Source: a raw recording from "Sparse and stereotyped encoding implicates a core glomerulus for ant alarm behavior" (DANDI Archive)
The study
The authors image odour-evoked calcium signals in the antennal lobe, the brain's first smell centre, of living clonal raider ants (Ooceraea biroi). They ask how alarm pheromones are represented across its glomeruli and how alike this is between individuals.

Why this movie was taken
It is one of many recordings, each with one alarm pheromone, general odorant or paraffin oil control; this ant belongs to the general odorant set. Here 48% propionic acid was given from 2.3 to 7.3 s to a 60-day-old worker. GCaMP6s in olfactory sensory neuron axons brightens as calcium rises. Right antennal lobe by two-photon; up is lateral, right anterior, though the picture may be rotated or mirrored. Left panel: fluorescence, dim planes brightened. Right panel: largest dF/F among the planes against the first two volumes, black 0% or less, white +189%; falls are not shown. Forty volumes, about 1.2 s apart, 0 to 47.18 s; 0.385 µm pixels. Maximum projection of 8 of 33 planes (35-140 µm deep), so depth is lost. Sideways movement was corrected; movement or depth drift can leave speckle, patches or bright edges. Not chosen for its content; it may be uneventful.

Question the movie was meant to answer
Does fluorescence in the antennal lobe change around the propionic acid stimulus, and if so where, when and for how long?

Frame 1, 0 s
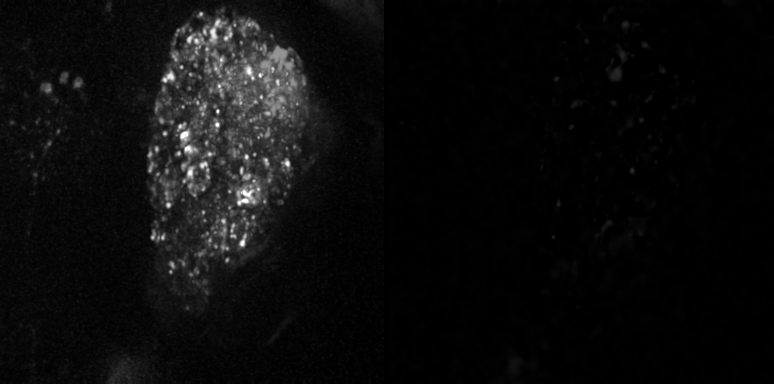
The antennal lobe is at rest, before any odour arrives. It is packed with glomeruli, the knots of neuropil where sensory axons from the antenna meet projection neurons and local interneurons; only the sensory axons carry GCaMP6s here. In insects generally, neurons expressing the same receptor converge on the same glomerulus, so an odour becomes a spatial pattern of active glomeruli. Odour binding depolarises the antennal neurons, spikes open calcium channels in their terminals, and the indicator brightens before projection neurons carry the message onward.

Resting fluorescence outlines the whole lobe as a compact oval. The bright grains within it are probably axon bundles, varicosities or terminals with much indicator, so brightness here need not mean firing. A few labelled spots outside the lobe cannot be identified.

The change map is nearly empty, with faint scattered patches that fit resting fluctuation, noise or slight movement. Because this volume helps define the baseline, that darkness does not prove the axons are silent.

Propionic acid, due at 2.3 s, tests which axons respond and for how long. In other insects, many acids are sensed through ionotropic receptors; if this indicator is confined to odorant-receptor neurons, part of the acid response could go unseen.

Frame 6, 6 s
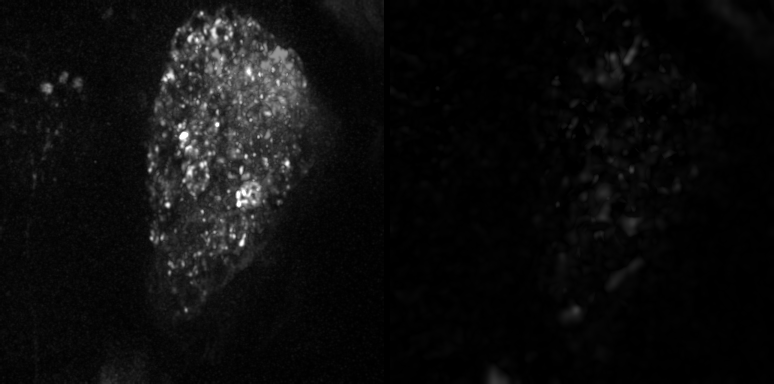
The sensory axons show no strong, glomerulus-filling calcium rise, even though this volume falls well within the propionic acid pulse. Averaged over the lobe, resting fluorescence has stayed within about 2% of its starting level. From about the time the odour arrived, weak patches appeared across the lobe, and a group near its lateral end (if the stated orientation holds) has persisted for several volumes. That could be a small calcium rise in a few axon terminals.

Slight movement of the brain explains much of the pattern better. Tissue outside the lobe brightened at the same time, the gain that has just appeared along the lobe's medial, anterior side is a streak, and a crescent beside one brightly labelled glomerulus came, went and returned between volumes. Calcium entering a glomerulus's terminals should fill much of it and, with GCaMP6s, decay smoothly rather than blink at one edge. The odour or its airflow may have made the ant move, but that is a guess.

In a published GCaMP6s line of this species the Orco promoter drives the indicator (PMC11265976). If this ant carries it, acid-sensing neurons without Orco would go unseen, so weak signal here does not mean the ant fails to smell it.

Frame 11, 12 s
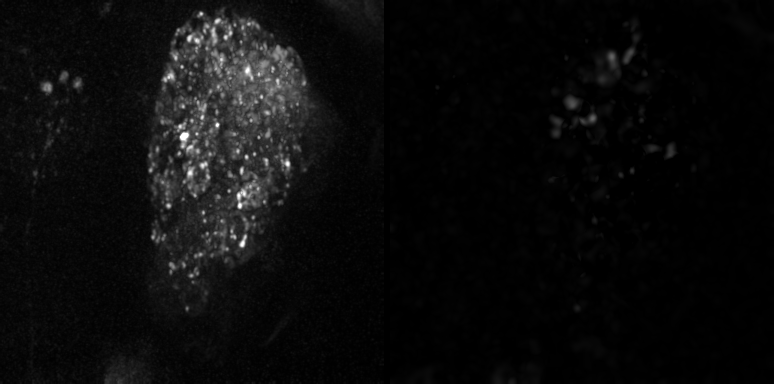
The whole antennal lobe is dimming, so the sensory axons are losing fluorescence rather than gaining it. Signal began to fall near the end of the propionic acid pulse and by 12 s was about 12% below its starting level, in all quarters of the lobe, while labelled spots outside it did not dim. The grain pattern changed little until about 11 s, so a depth shift alone explains the fall poorly. Odour could have lowered resting calcium, since some odours silence basal firing of fly sensory neurons (PMC5676773); acid reaching the axons could also quench the indicator, and a focus change remains possible. The change map cannot show falls.

No glomerulus-filling rise starts with the odour and decays after it. The streak along the lobe's medial, anterior edge and the tissue gain outside vanished by 8 s, when a dim ring at the medial end came back into view, so the brain also moved slightly.

The lateral patch faded at 10 s and returned at 11 s, unlike a sustained calcium rise. By 12 s several compact spots had joined it, mostly in the lateral, posterior part, nearly 5 s after the odour ended. These could be late calcium entry into a few terminals or labelled grains moving into the imaged planes. Smooth decay in the coming volumes would favour calcium.

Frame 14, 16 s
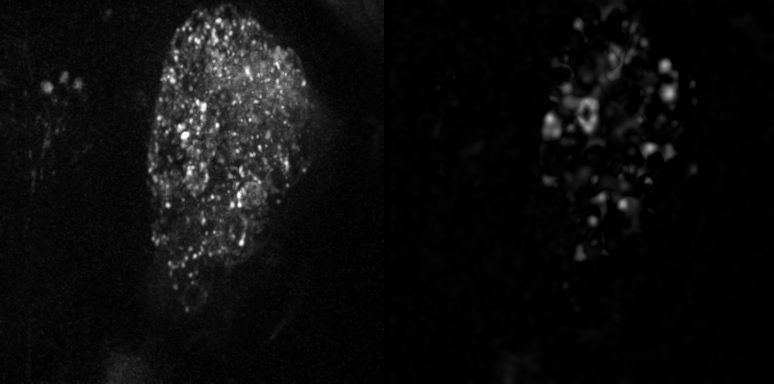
The antennal lobe is probably sliding in depth, carrying different parts of its sensory arbors into the imaged planes, rather than answering the odour late. The spots grew in every volume, about 6 to 9 s after the propionic acid ended, with no sign of a smooth decay. New ones spread from the lateral, posterior part to the anterior edge and the middle of the lobe. The lobe-wide dimming bottomed at 13 s, about 13% below the start, and has recovered slightly, so local gains and general loss overlap.

Matching changes in resting structure support drift: new bright grains appeared where a ring formed in the posterior half, while the brightly labelled anterior glomerulus dimmed and lost grains. The ring could be a glomerulus coming into view, since in other Hymenoptera sensory axons often end in a glomerulus's outer layer, leaving a paler core.

A slow calcium build-up in some terminals cannot be excluded, but it would need ongoing or delayed firing, with GCaMP6s brightening throughout. Its spread over many small sites, mostly without whole glomeruli filling, makes that less likely.

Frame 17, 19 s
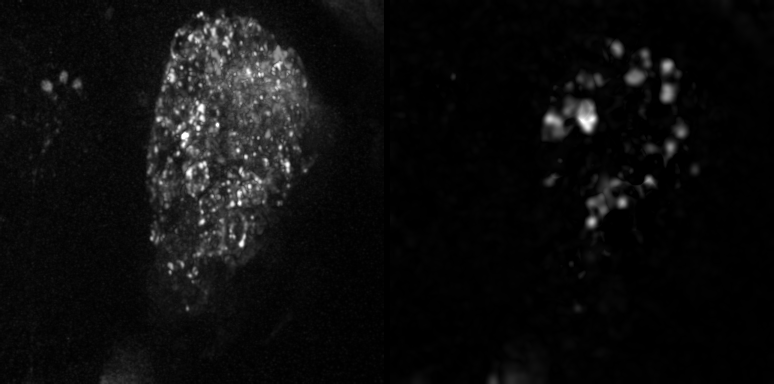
The antennal lobe seems to have shifted once more and then returned to slower drift, leaving different axon terminals in the imaged planes. Between 16 and 17 s, many weak gains across its lateral part and middle vanished together within one volume. GCaMP6s could hardly lose calcium signal that fast at so many sites. At the same step the labelled outline drew in at its lateral end, and the ring at the medial tip began to fade, as a change of depth would cause.

The remaining sites then held their positions through 19 s. The posterior ring closed into a patch, brightest at its medial end, perhaps because the planes moved from the middle of a terminal-rich shell toward its cap. This patch now comes closest to a glomerulus-filling calcium rise, so late firing remains possible there. However, it strengthened about 10 s after the propionic acid ended, and separate spots along the lateral and anterior margin were still gaining, so drift remains the better explanation.

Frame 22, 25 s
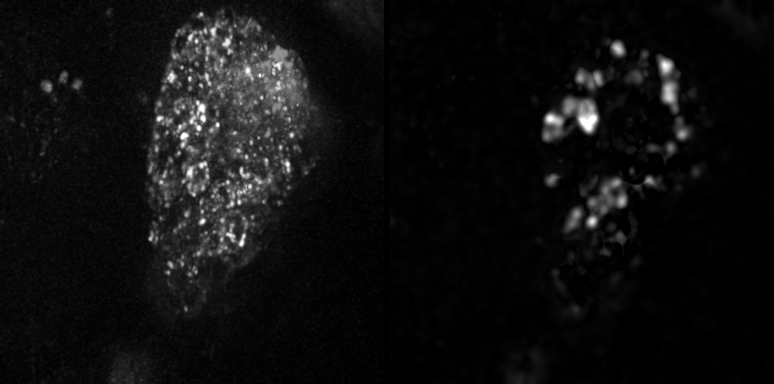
The antennal lobe is still creeping through the imaged planes, and its sensory axons show no odour-like rise and decay. The lobe-wide dimming that followed the odour has reversed: average fluorescence regained its starting level at about 21 s and is now some 3% above it. Recovery from an odour effect could look like this, but so could drift bringing more labelled tissue into view.

The posterior patch that came closest to filling a glomerulus kept its shape and its brightest medial end, and has not faded some 18 s after the propionic acid ended. GCaMP6s usually dims within a few seconds once firing stops, so a calcium explanation would need terminals that keep firing. Lasting displacement of labelled terminals explains the plateau more simply.

Other sites changed slowly and in opposite directions. A new spot appeared beside the cluster in the middle of the lobe at 21 s and stayed. Two spots on the anterior margin strengthened and merged by 25 s, where a labelled clump also became clearer, while a neighbouring lateral spot faded. The faint ring at the medial tip returned by 24 s. Independent activity in separate axon groups remains possible, but such reappearing outlines favour drift.

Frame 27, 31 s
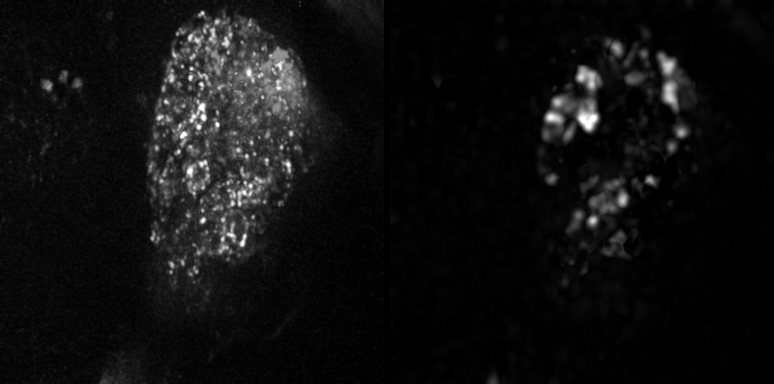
The antennal lobe is still moving through the imaged planes, apparently with small back-and-forth shifts on top of the slow creep, and its sensory axons still show no rise and decay tied to the odour. The ring of labelled terminals at the medial tip faded by 29 s, partly returned at 30 s and was almost gone at 31 s, in both resting fluorescence and the change map. Calcium entry alone would not make a resting outline blink like this.

The posterior patch kept its bright medial core but no longer its shape. From 29 s the terminals just lateral to it brightened and began to join it, and by 31 s new spots had appeared along its sides. Meanwhile a faint haze spread beside the anterior-margin spots, a patch in the medial half strengthened, and a small site medial to the anterior spots weakened.

Spontaneous firing could add to the posterior gains, but more than 20 s after the propionic acid ended, displaced terminals remain the likelier cause.

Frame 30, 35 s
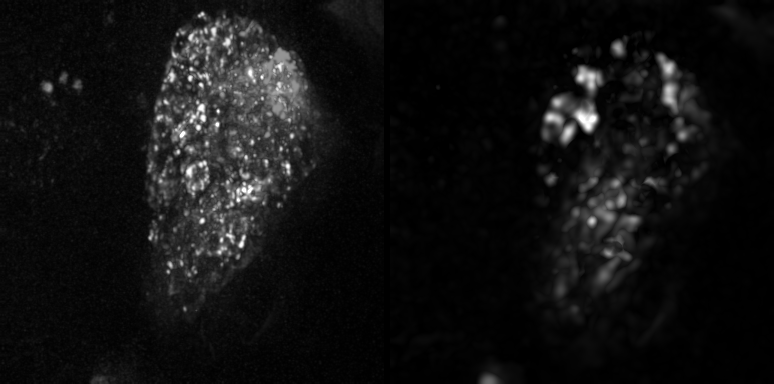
The antennal lobe has made an abrupt movement, most visible in its medial half, and its sensory axons still show no odour-like response. A smaller shift came first: faint gains reached the medial tip at 33 s and largely withdrew by 34 s. Then, within one volume at 35 s, a broad haze of streaks spread from the middle of the lobe past its medial end.

GCaMP6s can rise quickly enough for a sudden burst of firing to be considered, but the streaks cross the tissue without filling separate glomeruli. Patches outside the lobe brightened in the same volume. The resting anatomy changed too: labelled material extended the medial end, and a ring of terminals near the anteromedial edge lost its outline. Probably the ant moved, perhaps by a muscle or gut contraction.

The posterior patch hardly changed, so the tissue may have moved unevenly. A sudden reversal of the haze would support movement; a smooth decay would favour calcium.

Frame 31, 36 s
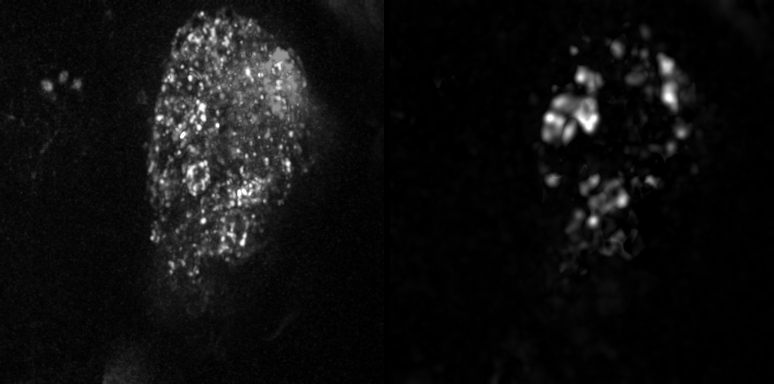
The medial half of the antennal lobe has sprung most of the way back, so the event at 35 s was probably a brief movement rather than a burst of firing in the sensory axons. The haze of streaks collapsed within one volume, and the gains outside the lobe went with it. GCaMP6s in strongly active terminals would normally leave a fading tail over several volumes. The resting anatomy reversed too: the labelled material that had extended the medial end drew back, and tissue beyond that end changed position.

The return leaves the earlier pattern exposed. The posterior patch and anterior-margin spots remain strong, and a cluster of small spots and partial rings persists in the medial half. Those sites probably reflect the slower displacement of labelled terminals, although ongoing firing in a few axons cannot be excluded. Nearly 29 s after the propionic acid ended, nothing ties them to the odour. What moved the tissue remains unknown; a brief muscle or gut contraction would fit.

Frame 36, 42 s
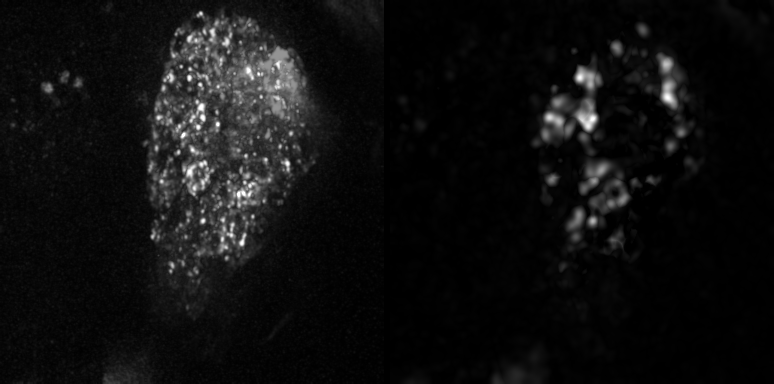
The antennal lobe has gone back to slow drift with small jolts, and its sensory axons still show no change tied to the odour. A new patch appeared at 39 s, just lateral to the cluster in the medial half, and stayed. By 40 to 42 s that cluster had become a clearer ring around a dark core, which could be the terminal-rich shell of a glomerulus sliding into better view.

The posterior patch kept its position but dimmed unevenly, mostly away from its bright medial core. A slow fall in calcium could do this, but the resting anatomy changed too: a bright clump of terminals near the anteromedial edge lost intensity after 39 s. Tissue beyond the lobe's medial end brightened at 40 s and again at 42 s, which points to continued movement.

Some axons may still be firing on their own, but some 35 s after the propionic acid ended, displacement remains the likelier cause.

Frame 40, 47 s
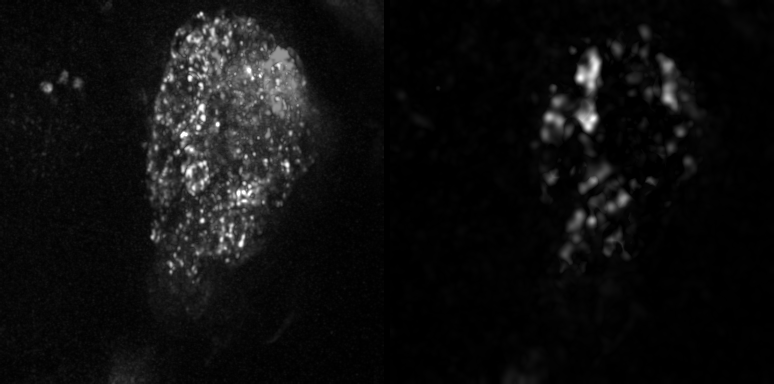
The antennal lobe held nearly still until 46 s, then jolted again in the last volume, so its sensory axons end the recording without a recognisable calcium rise to propionic acid. The ring in the medial half kept its dark core through 46 s, then lost its lateral side within one volume. The patch lateral to it dimmed at the same step, as did parts of the posterior patch and the anterior-margin spots, while new spots appeared at the medial end. Resting anatomy changed too: the faint label at the medial tip nearly disappeared and fresh grains appeared posteriorly, which favours movement.

The terminals just lateral to the posterior core lengthened, shrank and lengthened again between volumes, ending brighter. Spontaneous firing could contribute there, but the flicker suggests displacement.

Across the recording, gains mostly built up after the odour ended and persisted some 40 s later. The change most closely timed to the odour was the lobe-wide dimming that reached about 13% at 13 s and had reversed by 21 s, which the change map could not show. Small odour responses could still be hidden by drift.

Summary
The antennal lobe receives smell input from the antenna. Sensory axons end in glomeruli, and when they fire, calcium enters their terminals and brightens GCaMP6s. A clear excitatory response would fill particular glomeruli soon after odour arrival, then fade.

The sensory axons showed no such response here. Only weak patches appeared in the change map during the propionic acid pulse (2.3 to 7.3 s). From the end of the pulse the whole lobe dimmed, reaching about 13% below its start at 13 s and recovering by about 21 s. Stronger local gains built up from 12 s. By 16 s they formed many spots and a posterior ring, which became a patch by 19 s and stayed strong past 36 s. Resting structure changed alongside, so the brain was probably drifting in depth and bringing different terminals into the imaged planes.

An abrupt disturbance at 35 s largely reversed by 36 s, as brief movement would. Slow drift resumed, and the lobe jolted again at 47 s. Spontaneous firing may have contributed, but these data cannot separate it from displacement.

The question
The movie answers this only partly. The fluorescence change most closely timed to propionic acid was a fall, spread over the lobe from about 7 to 20 s and invisible in the change map. No convincing rise was tied to the odour. Weak patches during the pulse lay mainly near the lateral end, with similar gains outside the lobe. In the same ant a similar weak pattern accompanied ethanol but not a second propionic acid trial, which points to movement.

The largest gains came after the odour: in the lateral-posterior part, along the anterior margin and in the medial half. Several lasted to 47 s, some 40 s after odour offset. They did not recur at the same sites in the second propionic acid trial, and in another ant paraffin oil alone gave large, lasting gains as the tissue shifted. A strong, widespread excitatory response in the labelled axons is therefore unlikely, though small or delayed ones could be hidden by drift.

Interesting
1. The lobe dimmed after the odour while its grain pattern was at first nearly unchanged and labelled spots outside it did not dim. A second trial in this ant fell about 6% by 12 s, and two other ants given the acid fell about 15%; ethanol in this ant gave only about 5% by then, in a slow decline that did not recover. The axons may lose resting calcium, as when odours silence basal firing in flies (PMC5676773), or acid may quench GCaMP6s. Confidence is moderate for the fall and low for its cause, since movement also changed brightness in the paraffin oil recording. A calcium-independent, acid-insensitive marker would test it.

2. The medial half was disturbed at 35 s and largely recovered by 36 s, while the posterior patch barely changed. The brain may deform unevenly when a muscle or the gut contracts. Confidence is moderate for movement and low for its source. Faster imaging and video of the body would test it.

3. A strong acid evoked no obvious excitation. A published GCaMP6s line of this species drives the indicator from the Orco promoter, yet propionic acid activated at least one glomerulus in it (PMC11265976). Here, acid receptors without Orco may be unlabelled, or responding glomeruli may be too weak or lie between the displayed planes. Confidence is low. Labelling ionotropic-receptor neurons and repeated trials with oil controls would distinguish these.

